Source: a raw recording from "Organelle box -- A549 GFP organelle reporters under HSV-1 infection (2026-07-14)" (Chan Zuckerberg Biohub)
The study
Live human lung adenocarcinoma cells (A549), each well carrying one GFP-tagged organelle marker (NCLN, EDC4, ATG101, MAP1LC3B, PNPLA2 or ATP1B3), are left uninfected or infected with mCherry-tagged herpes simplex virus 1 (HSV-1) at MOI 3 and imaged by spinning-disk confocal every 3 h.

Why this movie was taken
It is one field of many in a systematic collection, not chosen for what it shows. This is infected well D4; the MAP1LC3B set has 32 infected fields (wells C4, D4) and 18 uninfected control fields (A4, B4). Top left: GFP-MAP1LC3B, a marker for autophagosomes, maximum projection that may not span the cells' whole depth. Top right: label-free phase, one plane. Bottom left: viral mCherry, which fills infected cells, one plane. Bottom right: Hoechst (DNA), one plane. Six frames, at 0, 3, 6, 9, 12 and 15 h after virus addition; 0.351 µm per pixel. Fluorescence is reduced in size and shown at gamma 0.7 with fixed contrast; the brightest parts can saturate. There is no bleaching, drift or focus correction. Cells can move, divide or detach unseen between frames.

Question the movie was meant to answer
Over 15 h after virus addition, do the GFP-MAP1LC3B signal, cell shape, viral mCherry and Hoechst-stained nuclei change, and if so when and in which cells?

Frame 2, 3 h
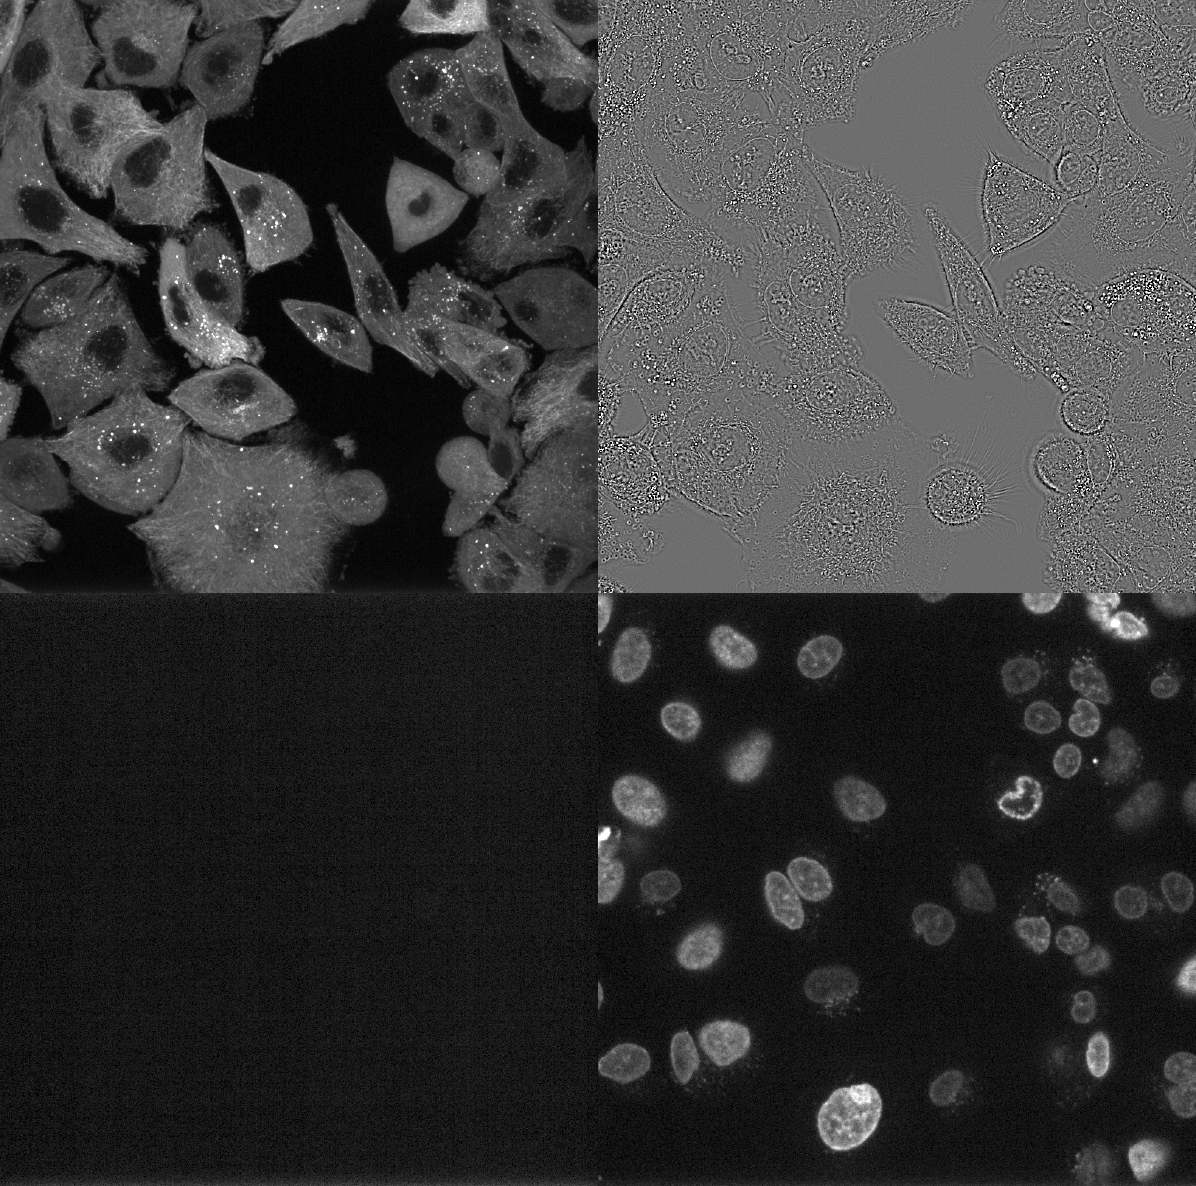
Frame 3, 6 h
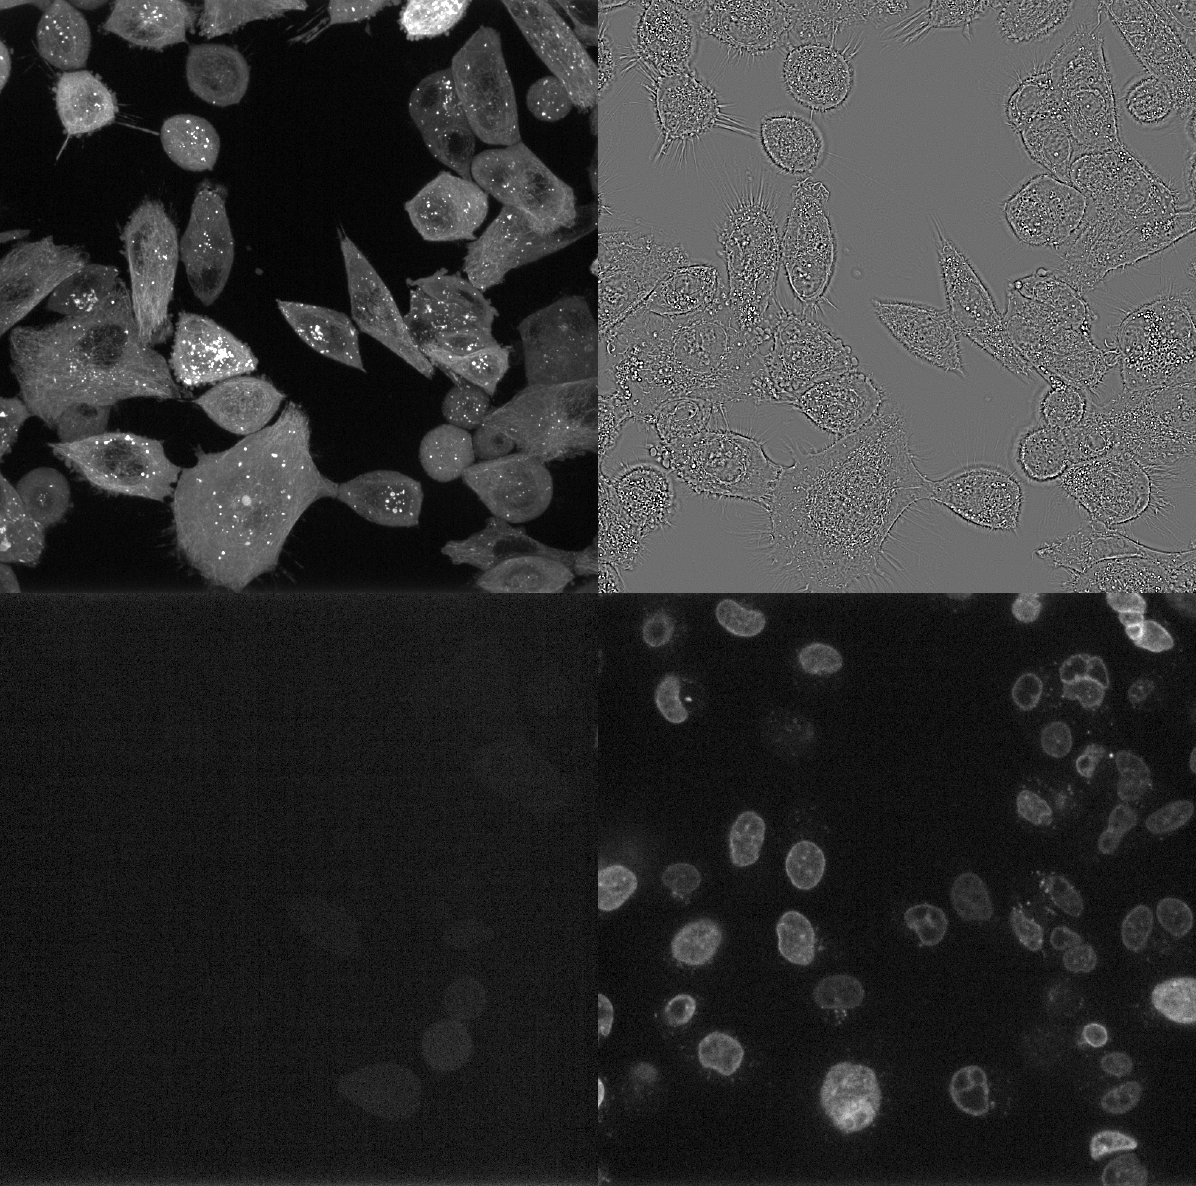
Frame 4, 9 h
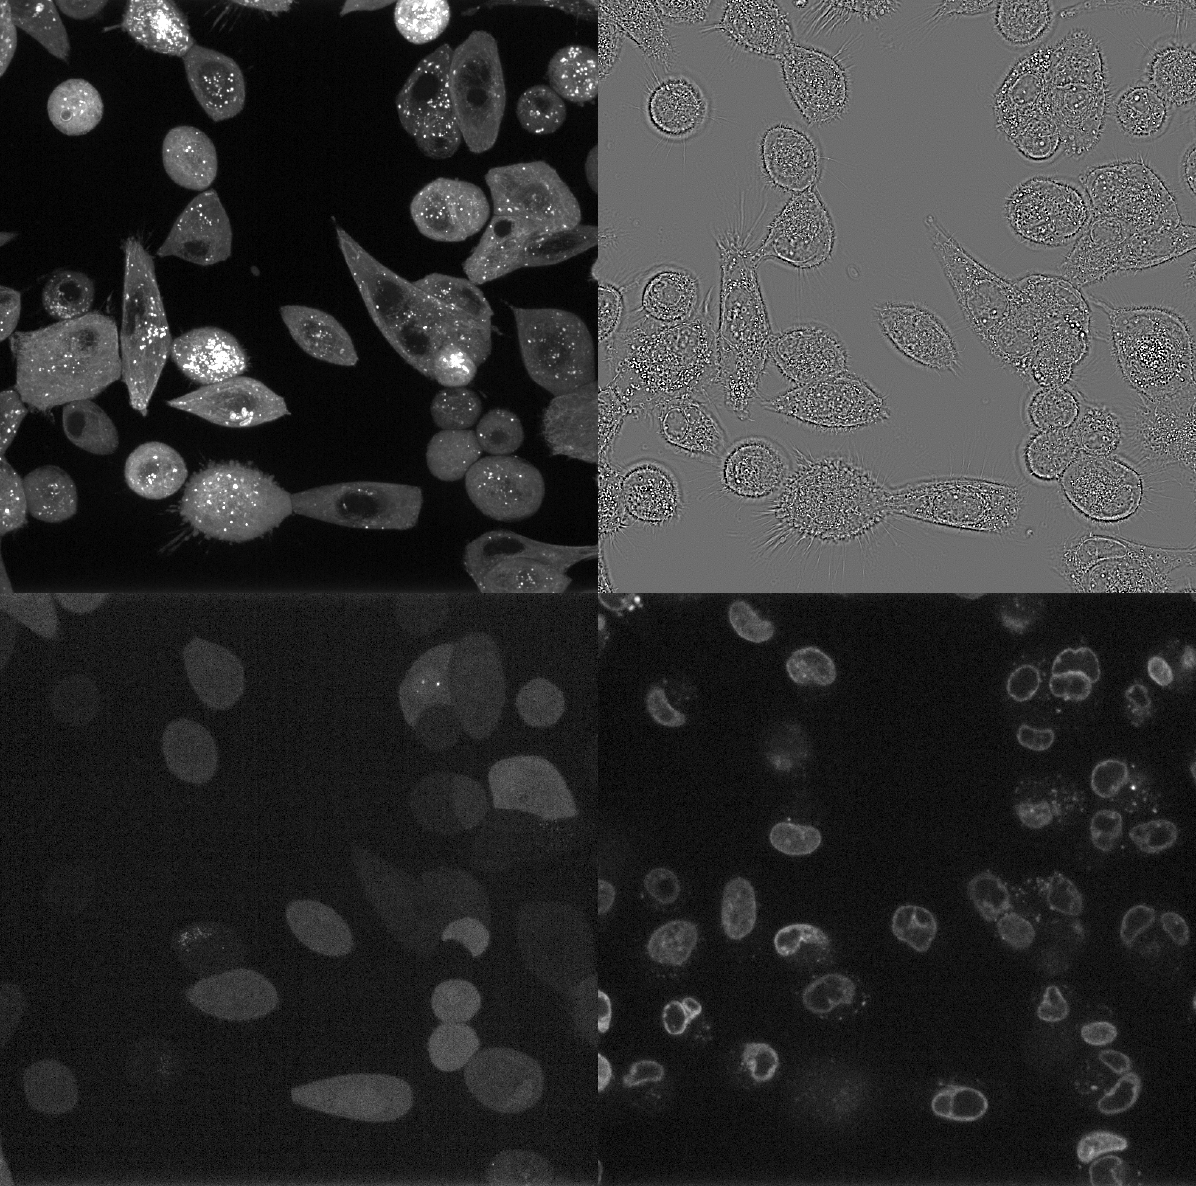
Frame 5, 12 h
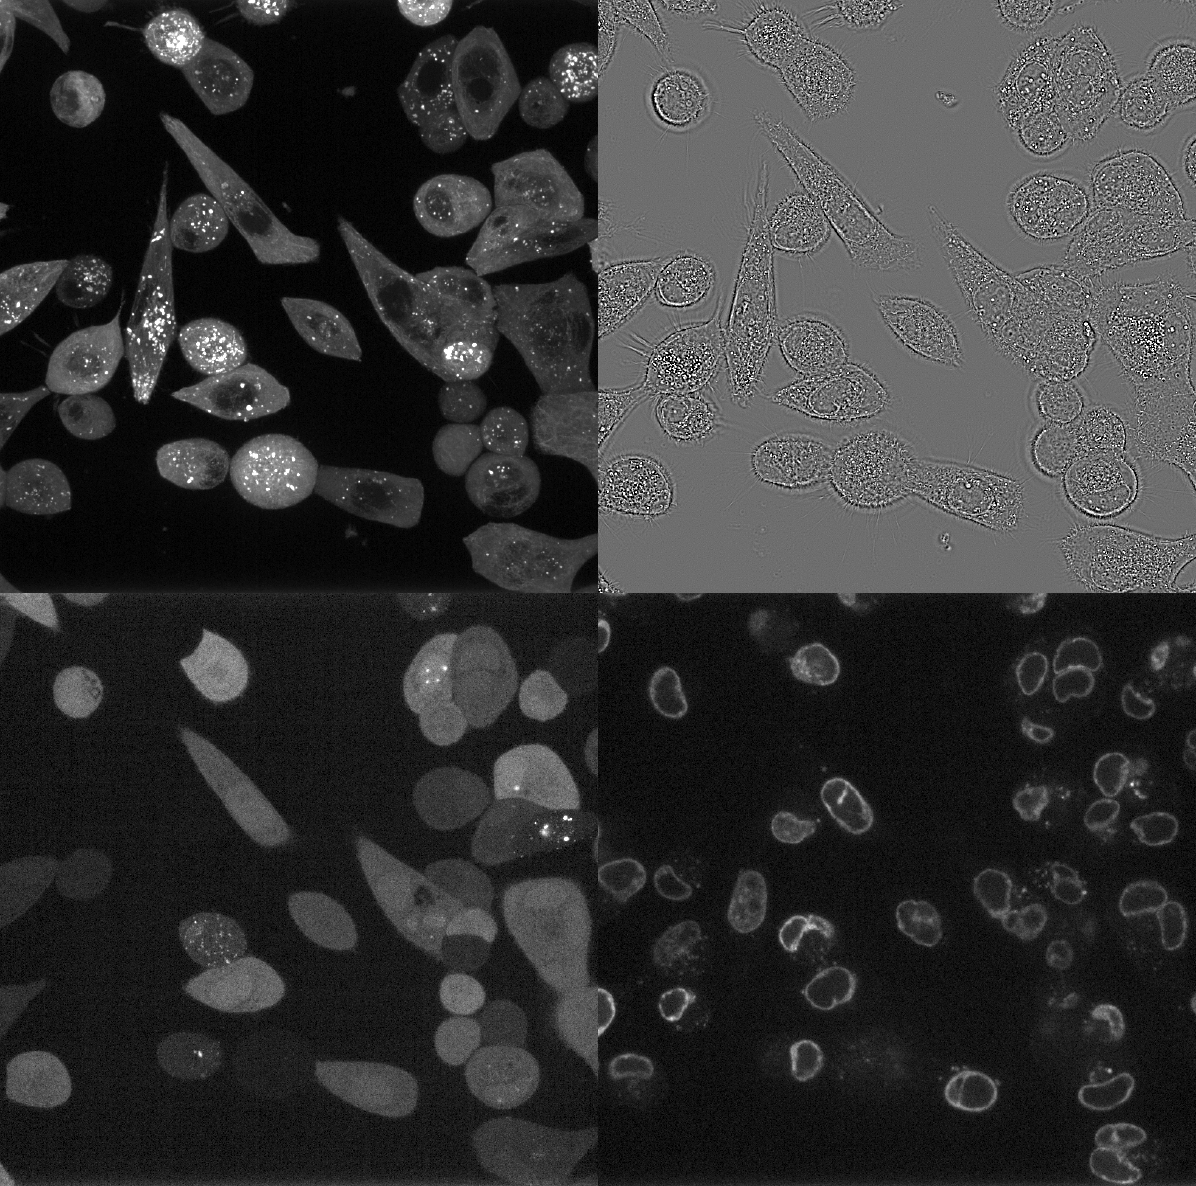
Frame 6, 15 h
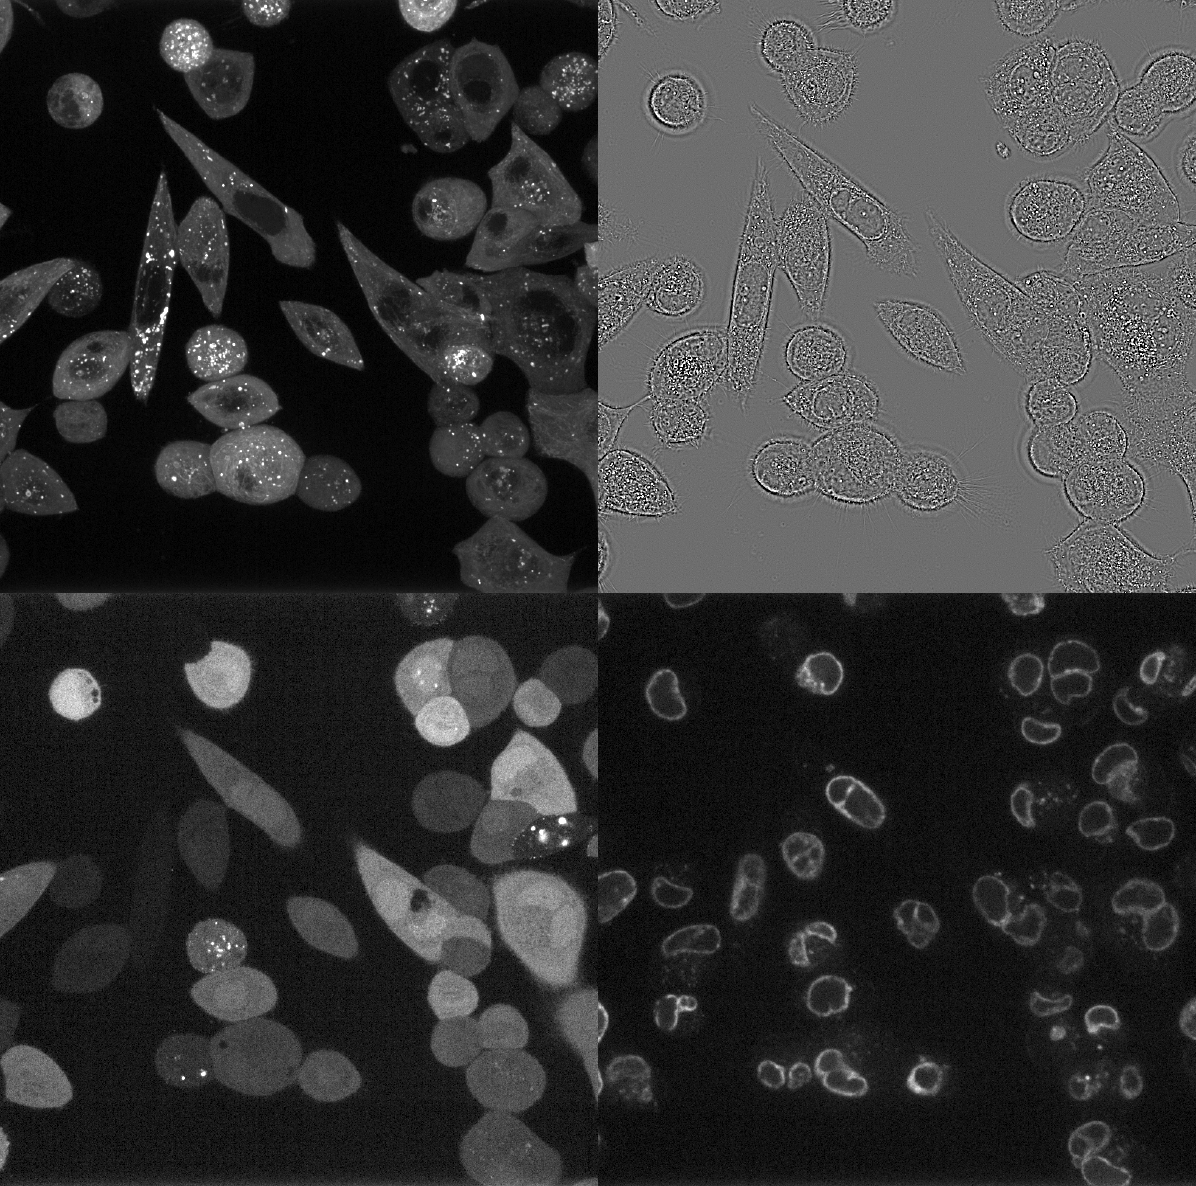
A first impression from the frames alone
Bright mCherry spots form in cells that carry, or recently carried, many LC3 puncta. Seen: discrete mCherry spots appear in the packed cell from 9 h, in the punctate upper right cell from 9 h, and in the giant cell's left-hand neighbour at 12-15 h, while most infected cells have smooth reporter. Each of these cells is or was LC3-rich. Known: mCherry tolerates acid and proteases better than GFP, which is quenched in lysosomes. Inference: the spots may be reporter delivered by autophagy into lysosomes, which would indicate continuing flux and explain why spots do not overlap LC3. Aggregates or virus-containing structures remain possible.

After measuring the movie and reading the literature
Viral red spots are mostly inside the nucleus
Bright red spots do form in some herpes-infected cells, but about two thirds lie inside the nucleus outline and they were no more common in autophagosome-rich cells, so most cannot be viral reporter delivered to lysosomes; what they are made of was not tested.

Untested first: no capsid or lysosome stain, no autophagy block and no construct name are available, so what the spots are made of is inference.

The first reader saw bright mCherry spots in a few infected cells, judged these cells LC3-rich, and suggested reporter delivered by autophagy to lysosomes. The spots are real. The LC3 link and the lysosome reading do not hold.

The detector finds almost no spots through 6 h in this field, then 9, 37 and 41 at 9, 12 and 15 h, and none in 6 of 6 uninfected frames. The three named cells carry them. But the cell with the brightest spots has few LC3 puncta, and an LC3-packed elongated cell is nearly smooth in mCherry. Across four infected fields, spot-positive regions have no more LC3 puncta than others at the same time (medians 4 and 5, p=0.89) or 3 h earlier (5 and 5, p=0.62). A strong planted link would have been found, a weak one could be missed. One intensity measure favours the reader in the main movie (p=0.002), from about three regions, and not in the other three movies.

Location says more. Of 269 spots in spot-positive regions, 186 lie inside the Hoechst outline against about 92 expected, with enrichment in 4 of 4 fields, and it survives shrinking the outlines. By region, 13 of 18 have a nuclear majority. Five do not, including the packed cell, and in the main movie only 1 of 3 does; there the nuclear fraction falls to 0.36 by 15 h. The upper right cell's spots lie in a nucleus that excludes GFP-LC3. The packed cell's 9 h spots lie mainly inside its nuclear ring, with many cytoplasmic later. Autophagosomes and lysosomes are not nuclear (established knowledge), so delivery to lysosomes cannot explain most spots. mCherry and Hoechst are single planes, so projection did not cause this, though a shared plane is assumed.

The likeliest cause is viral: capsid-protein assemblies or replication foci. Fluorescent VP26 viruses show such nuclear aggregates with smaller cytoplasmic spots (PMC3432071; PMC4664988). Against a capsid fusion, many cells are smooth and the record says mCherry fills infected cells; a soluble reporter concentrating in replication compartments remains possible.

What stays open is narrow: some cytoplasmic spots may be lysosomal. One field has a slight LC3-proximity excess (6/108, 2.3 expected, p=0.02), and GFP is a projection, so overlap is weak evidence. What is new is only the negative result on LC3.

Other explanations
1. Autophagic delivery to lysosomes: about 5% as main cause, about 15% for cytoplasmic spots in cells like the packed one. For: those spots are cytoplasmic by 12-15 h; a small LC3-proximity excess in one field, 6/108, p=0.02; higher LC3 intensity in the main movie; GFP quenching permits non-overlap. Against: most spots are nuclear; no LC3 link at the same time or 3 h before; the brightest spots are in an LC3-poor cell.
2. Soluble reporter concentrating in replication compartments: about 25%. For: nucleus brighter than cytoplasm in 96% of bright regions without the spot criterion (147 region-frames); broad nuclear patches; record wording. Against: compact very bright foci in dim cells and edge spots.
3. Bleed-through, hot pixels, autofluorescence: <3%. No control spots; no marked Hoechst excess at spots (median z -0.5 to 0.7).
4. Plane mismatch or loose outlines making cytoplasmic spots look nuclear: about 10%. Shrunken outlines still enrich in 4 of 4 fields, but a shared mCherry/Hoechst plane is assumed.

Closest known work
Nearest: PMC3432071 (opened, passages). HSV-1 with fluorescent VP26: nuclear and cytoplasmic capsid spots and large nuclear aggregates containing VP5/VP26, depending on tag, cell type and time; also in mRFP-VP26 and wild type later. Same: bright nuclear foci and smaller cytoplasmic spots. Differs: known construct, Vero and other cells, no LC3.
PMC4664988 (opened, passages): review; nuclear 'assemblons' are dead-end capsid-protein aggregates, driven by expression level and tag dimerization.
PMC7948757 (opened, passages): live imaging of dual-reporter HSV-1, including eYFP-VP26; infection stage differs between cells; no LC3 comparison in the passages read.
PMC12294389 (opened, passages): GFP-LC3B puncta in HSV-1-infected cells are cytoplasmic, not nuclear; replication compartments grow from small foci to large globules.
PMC2913958 (abstract only): a VP26 mutant virus aggregates capsids in the nucleus.
Left as new: only a negative result, no detected link between spots and LC3 load in A549 with this unnamed mCherry virus.

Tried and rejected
Rejected: hot pixels, autofluorescence and bleed-through; LC3 load at the same time, last frame, 12 h and top quartile and 3 h earlier, with a power check; loose nuclear outlines as the source of enrichment.
Projection: mCherry and Hoechst are single planes, so projection did not make the spots or their nuclear position. GFP is a projection, so LC3 overlap and non-overlap are weak evidence either way. Single planes miss spots elsewhere in the cell, so a 'spot-free' cell may have some.
Limits: cell regions are grown automatically from nuclei and may exchange spots between neighbours; regions repeat over frames; linking by nearest position; spots in very bright cells are under-detected; the left-hand neighbour and right-edge cell are seen but not among the 18 counted regions; fields in one well are not independent.

